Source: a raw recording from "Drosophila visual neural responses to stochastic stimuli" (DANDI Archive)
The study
The authors image motion-detection neurons in the optic lobe of living flies during visual stimulation. They alter ion channel expression in single cell types to ask how input timing relates to speed tuning. T4 (light edges) and T5 (dark edges) are direction-selective; T4 receives excitation from Mi1 and Tm3 and inhibition from Mi4 and the amacrine cell CT1.

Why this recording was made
It is one of many, across genotypes, and was not chosen for what it shows. In this female, tetanus toxin blocks synaptic output of CT1. T4 and T5 express GCaMP6f (brighter when calcium rises), imaged by two-photon at 930 nm. Left: fluorescence, fixed contrast. Right: dF/F against each pixel's 25th percentile in the clip, -34.4% (black) to +501.9% (white), dim pixels damped. The clip covers 0 to 59.69 s (raw frames 1-780 of 12762), four averaged per frame, about 0.31 s apart at the stated 13 Hz (a header says 3 Hz, taken as an error). Stimulus times and scale are not stored. Both panels are smoothed; motion correction can leave black margins and jumps, and stripes or uniform flicker are probably stray stimulus light. Bleaching is uncorrected.

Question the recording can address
Does calcium in T4 and T5 change during the session when CT1 output is blocked, and if so where and when?

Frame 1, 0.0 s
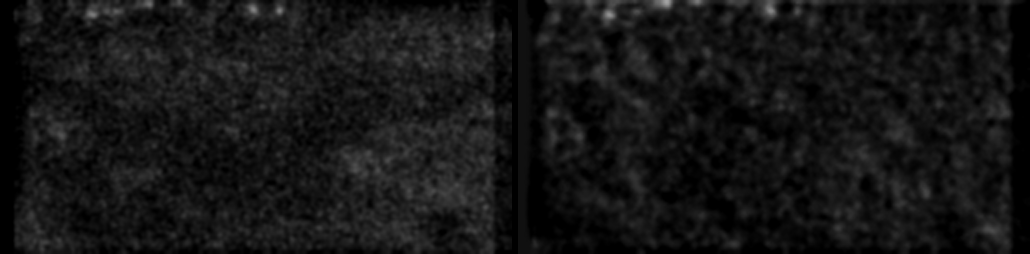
T4 and T5 neurons are near the low end of their calcium range here, since GCaMP6f is faint through most of the neuropil and dF/F is mostly close to baseline. T4 dendrites in the medulla compute motion of light edges and T5 dendrites in the lobula motion of dark edges. Both send axons to the lobula plate, sorted into four layers by preferred direction. In other work, direction selectivity arises because excitatory and inhibitory inputs reach each dendrite with different positions and delays. CT1, a single large GABAergic cell per side with nearly independent local terminals, supplies inhibition to both types. Here tetanus toxin, which cleaves synaptobrevin, should stop its vesicle release, while T4 retains Mi4 inhibition. The experiment asks how the neurons respond without CT1; losing it might enlarge responses or broaden tuning, but one fly without a control cannot show that.

A wedge of neuropil has somewhat higher resting fluorescence but no matching high dF/F, which suggests denser labelled processes rather than activity. A few small spots along one border are raised in both panels, possibly active T4/T5 terminals, although motion-correction edges could contribute. The labelled layers cannot be identified with confidence from this frame, and whether a stimulus is on is unknown.

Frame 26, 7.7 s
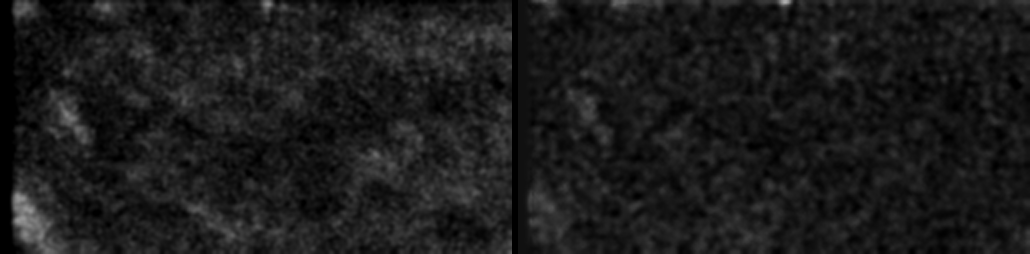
A small group of T4/T5 processes near one edge of the neuropil probably holds raised calcium for several seconds, while most of the population stays near baseline. An elongated cluster there climbs gradually, from baseline at 0.3 s to about 45% dF/F by 3.4 s and about 60% at 6.8 s, then halves by 7.7 s. GCaMP6f normally decays within about a second, so a real signal this long would need sustained or repeated input, perhaps from a stimulus in one part of the visual field or from less inhibition without CT1. Slow drift in depth could also produce it.

A second, separate group of upper arbors responds only briefly: it rises at 6.5 s, exceeds 100% dF/F at 6.8 to 7.1 s and is back near baseline by 8 s. That time course is what one burst of synaptic drive would give, so neighbouring arbors already show both brief and prolonged calcium.

The corner patch gains fluorescence through 7.7 s with only modest dF/F, so it is probably densely labelled neuropil settling into the plane after the brain shifted between 0 and 1.2 s. The border spots persist where alignment is least reliable, which weakens my earlier reading of them as active terminals.

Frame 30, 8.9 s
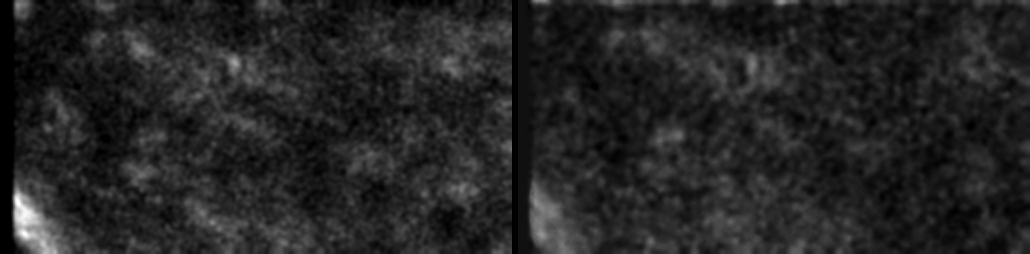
T4/T5 processes in several separate parts of the neuropil probably begin to raise calcium together, the first distributed change in this clip. From 8.3 s patches in the upper neuropil and near its lower edge gain both fluorescence and dF/F. They strengthen by 8.6 s, and processes on the far side join weakly by 8.6 to 8.9 s, while the lower patch becomes more diffuse. A rise over a few hundred milliseconds suits GCaMP6f following synaptic drive. A visual stimulus crossing many receptive fields could recruit such scattered groups in slightly different order, and without CT1 inhibition the excitation may be less restrained, though this fly alone cannot show that.

The patchiness argues against uniform stray light, but a small depth shift could still contribute. The elongated cluster fades as the others rise, so it is not sharing their drive. The corner patch now also gains dF/F from 8.0 s, so my reading of it as merely dense label settling into the plane is less secure.

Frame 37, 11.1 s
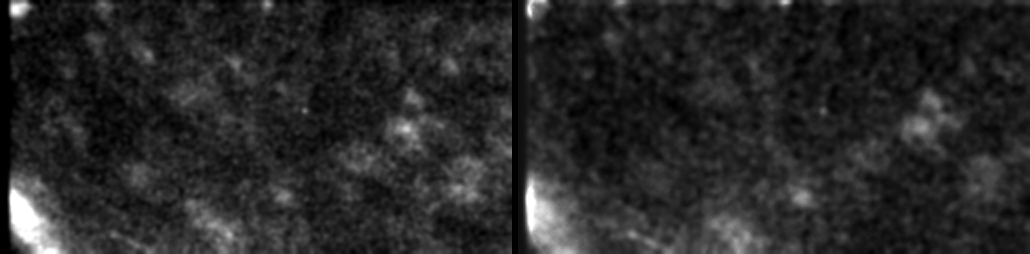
T4/T5 processes now respond as separate local groups, each on its own schedule, rather than as one population. As the upper patches fade from about 9.8 s, a cluster on the far side gains fluorescence and dF/F from 9.2 s, stays raised through 10.8 s and weakens slightly by 11.1 s. A group nearer the corner patch rises abruptly to about 170% dF/F at 10.2 s and has lost most of that by 11.1 s, while a neighbour of the far-side cluster builds from 9.2 s and is strongest at 11.1 s. Lower-edge processes, already moderately active since 8.6 s, strengthen again from 10.8 s.

This staggering fits retinotopic inputs delivering local motion signals at different times, probably from a changing stimulus. The brief group fits GCaMP6f decay; the longer one suggests repeated input. Opposite changes in nearby groups argue against stray light or a single depth shift, and revise my impression of a shared onset. The corner patch's interior also rises, from about 120% to 210%, but its brightest rim sits at the shifting alignment margin, so calcium there remains uncertain.

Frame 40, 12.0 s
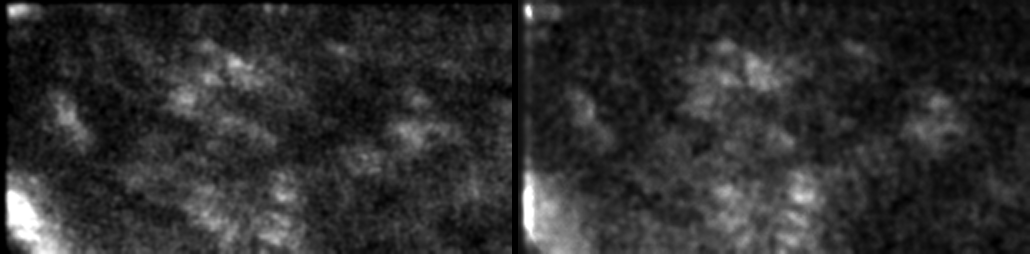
T4/T5 recruitment widens over this second, and its order hints at excitation moving inward from the corner side. Processes near the corner patch rise sharply at 11.4 s, with a thin neurite leading away. Upper arbors further inward respond at 11.7 s and spread into adjacent neuropil by 12.0 s, when the first group has lost over half its dF/F. Lower-edge processes strengthen over the same period, and the strip nearer the middle of the neuropil is still climbing, to about 240%, at 12.0 s. The brief first group fits a calcium transient decaying at GCaMP6f speed, although a small depth shift could also blur it.

The upper region was active about three seconds earlier, so its circuit can be driven again soon. Onset inward as the corner side decays could be an edge entering successive retinotopic inputs. The far-side group, raised since about 9.5 s, lies outside this order, so it probably has separate drive. Excitation evidently still reaches T4/T5 with CT1 output blocked; whether it is exaggerated cannot be judged here.

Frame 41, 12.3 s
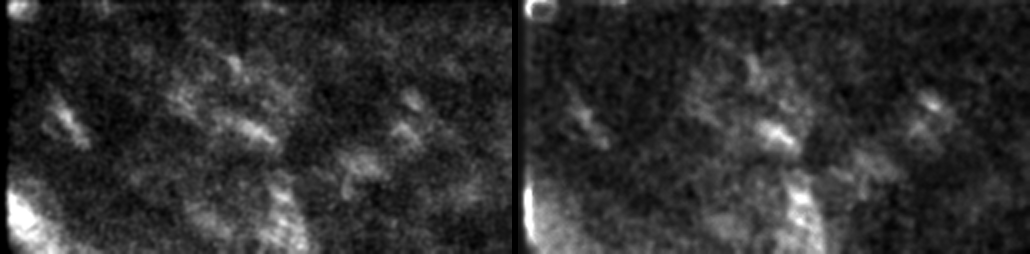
The T4/T5 excitation that began on the corner side now reaches the middle of the neuropil. An elongated process there, weak at 12.0 s, doubles its dF/F within 0.3 s to become one of the strongest signals, and the lower-edge group beside it strengthens into a continuous strip at about 300%. Arbors just above the middle process also begin to rise. Behind them, the upper processes, the corner-side group and the lower arbors nearer the corner all lose calcium.

Onset ahead and decay behind, in upper and lower arbors at once, fit a wide edge reaching the next retinotopic inputs. The rise is fast enough for GCaMP6f reporting fresh synaptic drive. On the far side the signal changes little overall, so the front has not clearly arrived there. Several structures sharpen together and the alignment margin changes, so a small tissue shift probably exaggerates the handover, but it would not by itself move activity in one direction across the whole neuropil.

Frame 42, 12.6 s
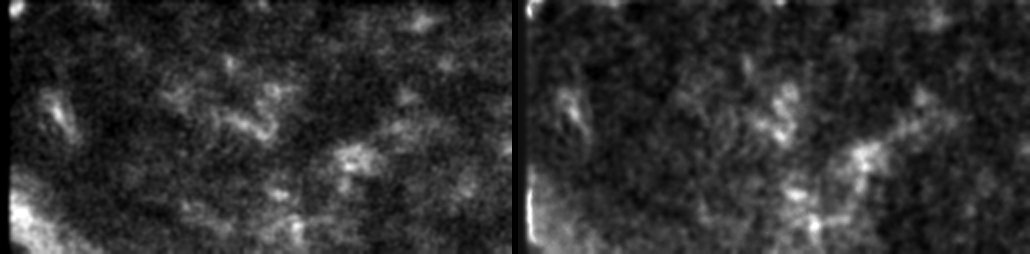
The T4/T5 front passes the middle of the neuropil and excites arbors between the lower-edge strip and the far side. A diffuse patch that was faint at 12.3 s becomes a compact cluster, strong in both fluorescence and dF/F, with a weak band of processes running from it toward the far-side group. Arbors above the middle process rise with it, so upper and lower parts advance together. The compact cluster lies beyond the middle process along the path already taken from the corner side, which fits an edge crossing neighbouring receptive fields.

Behind the front, the lower strip breaks into separate spots and its dF/F drops by about a fifth. The middle process changes shape but keeps most of its calcium, so its decay trails its recruitment; slow indicator decay or continued input could both explain that. The far-side spot that had just gained fades, so its rise was brief or partly movement. The elongated cluster at the opposite edge changes shape at the same moment, so a small depth or tissue shift probably contributes here too.

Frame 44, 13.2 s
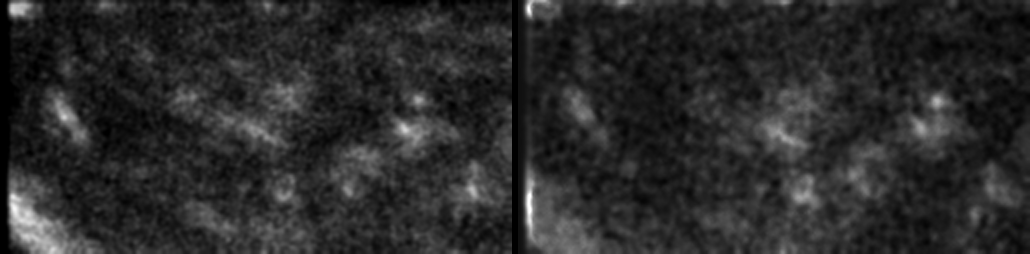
The T4/T5 front reaches the far side of the neuropil, completing a passage of about 1.5 s from the corner side. The compact cluster weakens by 12.9 s and is diffuse by 13.2 s. Meanwhile the far-side process strengthens to its peak at 12.9 s and holds two compact foci at 13.2 s, and a smaller group beyond it gains fluorescence with modest dF/F. Peak times run in order from corner-side arbors at 11.4 to 11.7 s, through the middle at 12.3 s, to the far side at about 12.9 s. That makes this a travelling front, probably an edge crossing neighbouring receptive fields. The far-side group was also active from 9.2 to 11.1 s, so it can be recruited repeatedly.

At 12.9 s a thin, curved neurite runs from the cluster toward the lower edge, but is mostly gone by 13.2 s. Calcium may briefly fill one process, but so fast a loss, with the neighbouring lower spot turning ring-like, makes a depth shift likely too. The middle process persists at more than half its peak, so either its input continues or its calcium clears slowly.

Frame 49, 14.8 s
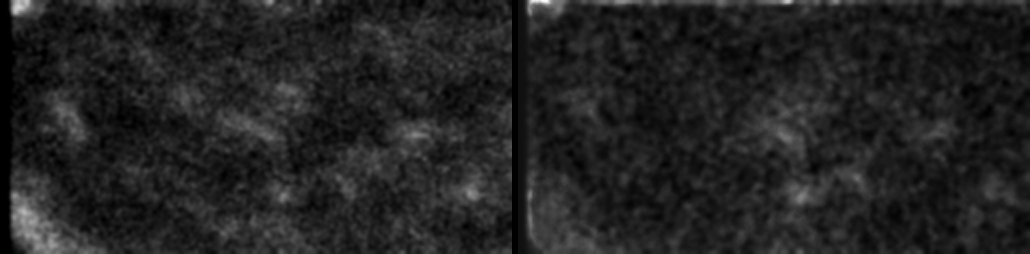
T4/T5 activity subsides over this interval, with no new group clearly recruited. The far-side process loses one of its two foci by 13.8 s and is faint by 14.8 s. No successor appears beyond it, as expected if the front has left the imaged field. The elongated cluster at the opposite edge falls from about 75% dF/F at 13.5 s to about 35% by 14.5 s. This common decline probably means excitatory drive has ended, leaving GCaMP6f to decay; a depth change could add to it.

Decay is uneven. The compact cluster falls quickly after its peak, with a time constant near 1 s, whereas the middle process and lower strip fall about three times more slowly and still hold about 85 to 110% dF/F at 14.8 s. That is long for one brief transient, so some input probably continues there. Calcium can therefore fall widely with CT1 output blocked, as expected if other inhibition or loss of input suffices.

The corner's bright rim vanishes at 13.8 s as the margin moves, which marks the rim as an alignment artefact; the interior declines smoothly, as the active arbors do, so part of its signal could be calcium.

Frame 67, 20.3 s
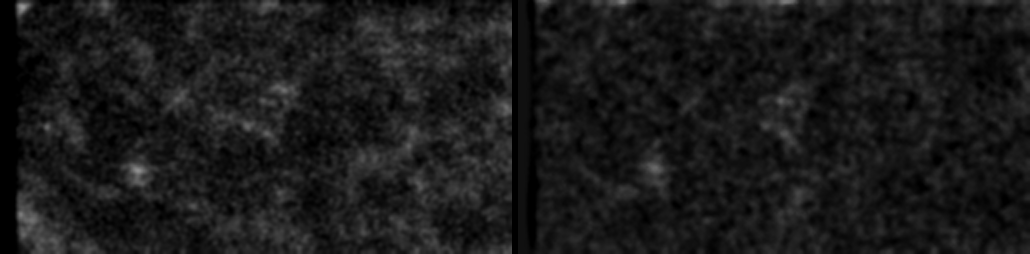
T4/T5 arbors settle slowly into a lull over these five seconds. The far-side group fades by about 16.6 s, while the middle process and the lower-edge arbors next to it keep weak dF/F of roughly 35 to 60% through much of the interval. The decline that began before 14.8 s therefore ends without fresh wide recruitment, probably because the stimulus paused or drives these cells less. With CT1 output blocked, the imaged neurons evidently do not stay highly active, though one fly cannot show whether this low level is normal.

The exception lies between the corner patch and the elongated cluster. A thin, curved neurite appears at 17.5 s, and the swelling at its end reaches about 50% dF/F by 17.8 s. It then fluctuates between about 25 and 60% until 20.3 s, when it looks most compact. A quick onset followed by an uneven plateau suggests repeated weak input, with focus changes modulating it; another thin process sharpening nearby at 20.3 s favours some drift. The corner patch loses both signals smoothly along with the arbors active earlier, so slow calcium clearance there is as plausible as drift.

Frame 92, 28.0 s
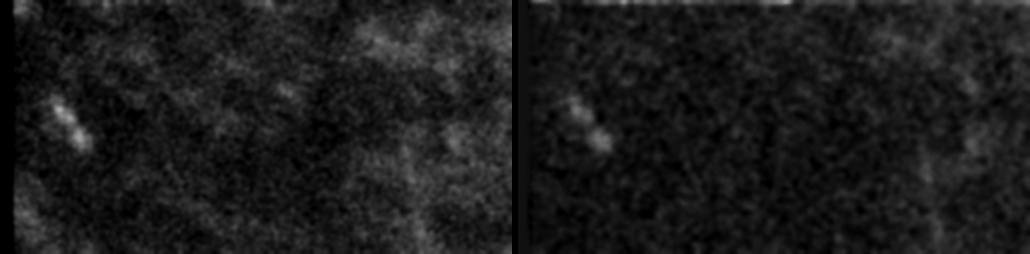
T4/T5 activity resumes after the lull with a second, weaker front, again from the corner side inward. The swelling active at 20.3 s has dimmed by 21.5 s. From 22.5 s an elongated cluster at the corner end, probably the one active early in the clip, gains fluorescence and dF/F. A strip of processes beside it and arbors above join at 24.0 s, lower arbors follow at 24.3 s, and arbors around and beyond the middle process peak at 24.6 to 24.9 s as the first ones fade. Far-side upper processes rise modestly from 25.5 s. This order matches the front of 11.4 to 12.9 s at roughly half its strength, so an edge probably crossed the same receptive fields in the same direction.

The cluster instead persists near 100% dF/F, peaks as two compact foci at 26.8 s and weakens by 28.0 s. More than five seconds exceeds one transient, so it probably receives sustained or repeated excitation. Weaker restraint without CT1 could contribute, but the neighbours' quick fall shows prolonged calcium is not general. The far-side processes also stay raised to 28.0 s. The alignment margin moves at 26.8 s, so tissue movement may have sharpened the cluster's peak.

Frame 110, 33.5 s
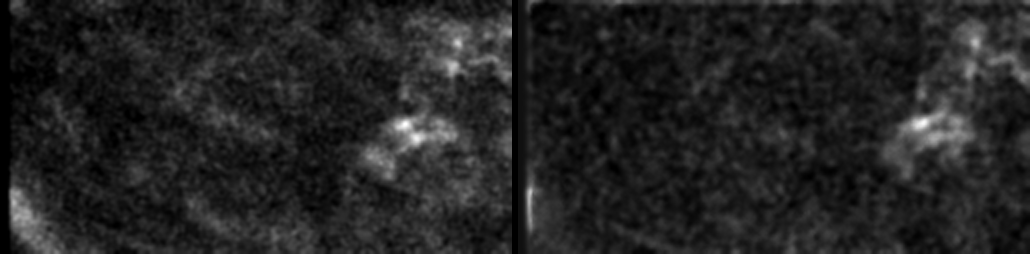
T4/T5 processes on the far side rise abruptly in calcium, the strongest recruitment since the lull. The far upper arbors, weakly raised until about 29.5 s, then quieten, and the branched cluster below them has been near baseline throughout. At 33.2 s the outermost upper processes respond first; by 33.5 s the branched cluster, a beaded process above it and a thin, curved neurite are all high in fluorescence and dF/F. The branched cluster goes from baseline to about 200% within 0.3 s, which suits GCaMP6f reporting fresh excitation, and filled neurites beside compact swellings suggest calcium throughout a few arbors, probably as an effective stimulus reaches their receptive fields. With CT1 output blocked, these cells are evidently quiet between drives, not continuously active.

The elongated cluster at the opposite edge fades to under 30% by 29.8 s, flickers once to about 55% at 30.8 s and has lost its dF/F by 32.6 s. A flicker this short could be brief renewed input or a focus change. The corner patch and its margin rim brighten at 33.5 s too, so a tissue shift may have brought some far-side processes into focus.

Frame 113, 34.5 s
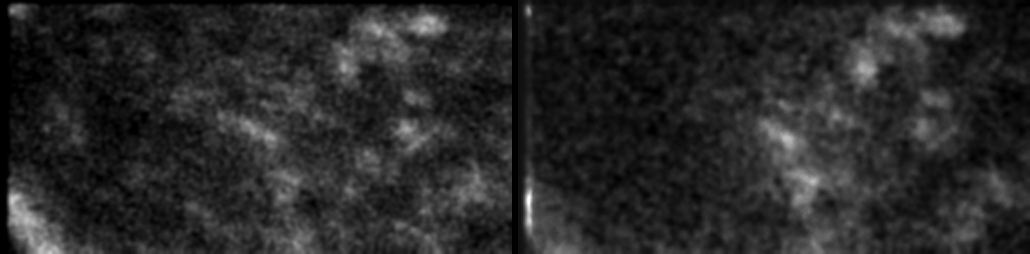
T4/T5 excitation now sweeps from the far side toward the middle of the neuropil, the reverse of the direction taken at 11.4 to 12.9 s and again at about 24 s. The far-side branched cluster peaks at 33.8 s as its inner part strengthens. By 34.2 s the signal has spread into a diffuse patch further inward, and by 34.5 s the middle elongated process and a group below it lead while the original cluster fades. Upper arbors follow a similar course: the beaded far-side process gives way to a band that peaks at 34.2 s, whose inner end gains a compact spot at 34.5 s.

Upper and lower groups advancing together suggest a wide edge or grating crossing neighbouring receptive fields on the retinotopic map, though stimulus timing is unknown. The same arbors can thus be driven in either order, as expected if different T4/T5 subtypes serve opposite directions or each subtype responds somewhat to both. Sideways tissue movement cannot easily explain a sweep this wide, but the thin neurite's loss by 33.8 s suggests some focus change. Local timing evidently survives with CT1 output blocked.

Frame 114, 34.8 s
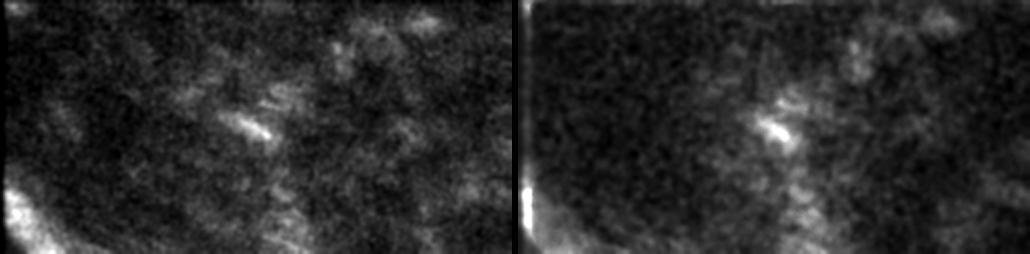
The T4/T5 activity sweeping inward from the far side now peaks across the middle of the neuropil. The elongated middle process becomes the strongest responder, at about 240% dF/F, and arbors just above it, the strip below it and processes at the lower edge all rise with it, so the front spans the neuropil from top to bottom. Meanwhile the far-side cluster falls to about 55% dF/F, roughly a fifth of its peak, and the upper band, including its compact inner spot, weakens. Fresh excitation of the middle arbors while GCaMP6f decays in those driven earlier extends the ordered sequence by one step. Arbors on the corner side of the middle process are only beginning to rise, so the front is probably still arriving there.

The corner patch and alignment margin also brighten, so a tissue shift may sharpen the middle process. It would not account for the far side falling as the middle rises.

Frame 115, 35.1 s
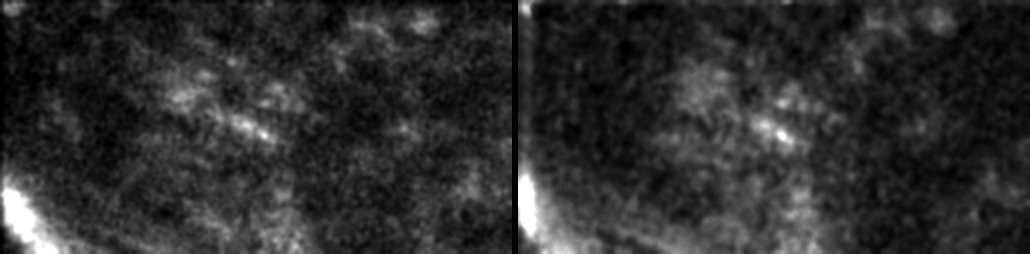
T4/T5 excitation now passes beyond the middle of the neuropil. A broad patch of arbors on the inner side of the middle process, only weakly raised 0.3 s ago, more than doubles its dF/F to about 150%. The middle process meanwhile dims and breaks into two foci, and the far-side upper band keeps fading. Onset ahead and decay behind, in the same direction as before, extend the ordered sequence and fit a moving edge or grating reaching the next retinotopic inputs.

The new patch is weaker and more diffuse than the middle process was, so it probably reflects modest calcium in many fine arbors, early in their rise or slightly out of focus. Below it, a band between the lower group and the corner patch doubles its dF/F in step, so the lower arbors appear to advance with the upper ones. The corner patch and its margin rim brighten further, so tissue movement probably adds to this lower band, but it explains the separate inner patch less easily.

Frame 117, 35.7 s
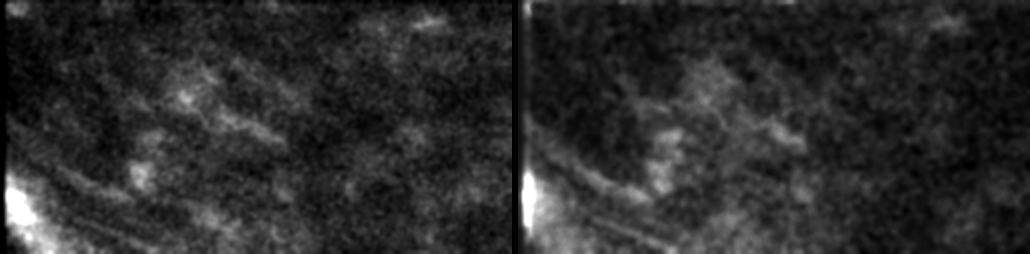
T4/T5 excitation takes two further steps in the same direction, now reaching arbors between the middle of the neuropil and the corner patch. The diffuse inner patch strengthens to about 185% dF/F at 35.4 s as a branched cluster beyond it rises. By 35.7 s the inner patch and the middle process have each dropped to about 130%, and signal in the newer cluster has shifted into compact swellings nearer the corner, now the strongest of these arbors. Successive onset and decay still fit an edge or grating crossing neighbouring receptive fields, with GCaMP6f fading behind it. The inner patch's peak at 35.4 s also supports my view that it was early in its rise.

A long neurite bordering the corner patch emerges at 35.4 s and is continuous by 35.7 s, perhaps carrying calcium along an active cell. However, other thin fibres sharpen too, including some above the middle process that gain little dF/F, so a depth shift probably contributes. The front's far end is therefore less certain than its earlier steps.

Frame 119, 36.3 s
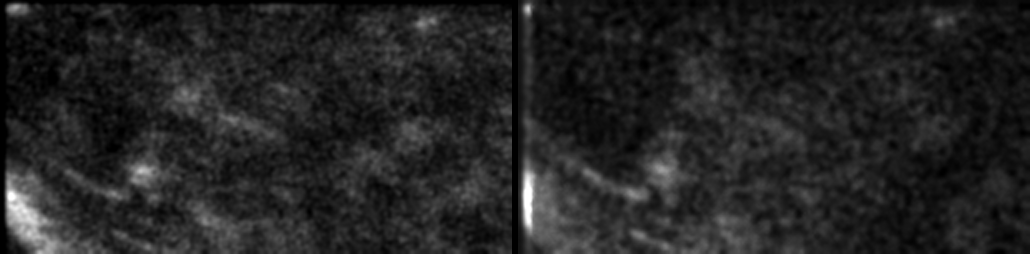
The T4/T5 sweep reaches the corner side of the neuropil and fades there, with no clear new group recruited behind it. The middle process and the inner patch decline together, to about 100% dF/F at 36.0 s and 70% at 36.3 s. Of the two swellings nearer the corner, the one farther from it fades first, while the nearer one stays compact at about 150%. The neurite beside the corner patch is strongest at 35.7 to 36.0 s, in a short segment and a terminal swelling, then weakens.

Decay in roughly the order of recruitment fits an edge or grating leaving these receptive fields, with GCaMP6f calcium clearing behind it. Passage from far side to corner side took a little over 2 s. With CT1 output blocked, T4/T5 calcium still falls promptly, with a time constant of roughly 1.5 s in the middle process, so loss of excitation or remaining inhibition is probably enough to end the response. The corner patch dims with the neurite, so a focus change may hasten that last fade, although slower calcium clearance in the patch would look the same.

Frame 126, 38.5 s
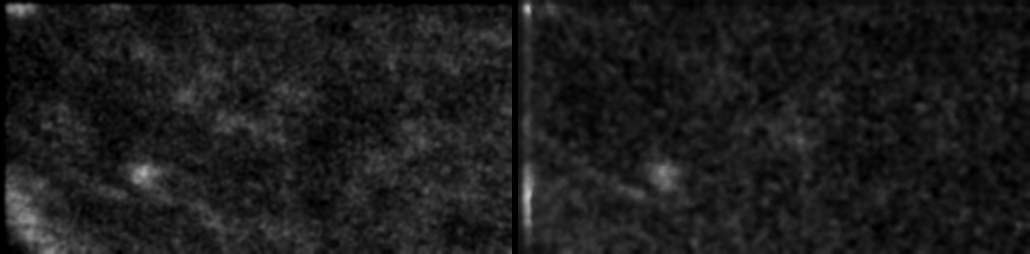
T4 and T5 return toward a lull after the sweep, except for one compact swelling near the corner that keeps its calcium raised. It stays at about 100 to 120% dF/F from 36.9 to 38.5 s, almost three seconds after it appeared, with only modest fluctuation. That outlasts a single GCaMP6f transient, so this site probably gets continued or repeated input, or clears calcium slowly. A bright resting structure that drifted into focus could look similar, but its neighbours do not persist as well.

The neurite beside the corner patch fades in pieces and keeps only a weak segment near the swelling. The corner patch dims with it, so a focus change probably contributes. Small arbors in the middle and some far-side processes regain slight dF/F between 36.6 and 37.8 s, then fade. No second front follows, so strong drive has probably ceased, and most T4/T5 arbors still settle with CT1 output blocked.

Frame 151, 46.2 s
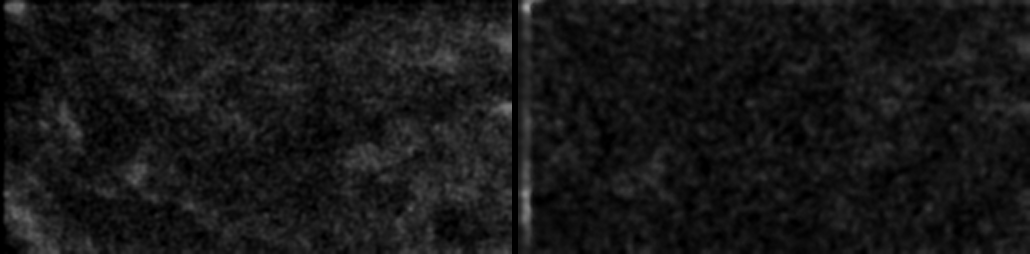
T4 and T5 stay in the lull for nearly eight seconds, and the last active site, the swelling near the corner, now loses its raised calcium too. Its dF/F declines steadily from about 105% at 38.5 s to half that by 39.7 s and to near baseline at 40.9 s. A time constant close to 1.7 s fits input that has ended and calcium that is clearing from the process. With CT1 output blocked, these neurons again stay quiet, probably because no effective stimulus is reaching them, although stimulus timing is unknown.

The swelling returns weakly and irregularly from 41.2 to 43.7 s, at about 30 to 60% dF/F, along with a faint segment of the neurite beside it, and both are lost by 44.6 s. That could be weak renewed input. The swelling also remains faintly visible in fluorescence when dF/F is low, so a resting structure moving in and out of focus is possible too. The smooth earlier decline suits calcium better than focus.

By 46.2 s some far-side processes are more distinct in fluorescence but gain little dF/F, so new recruitment there is not established.

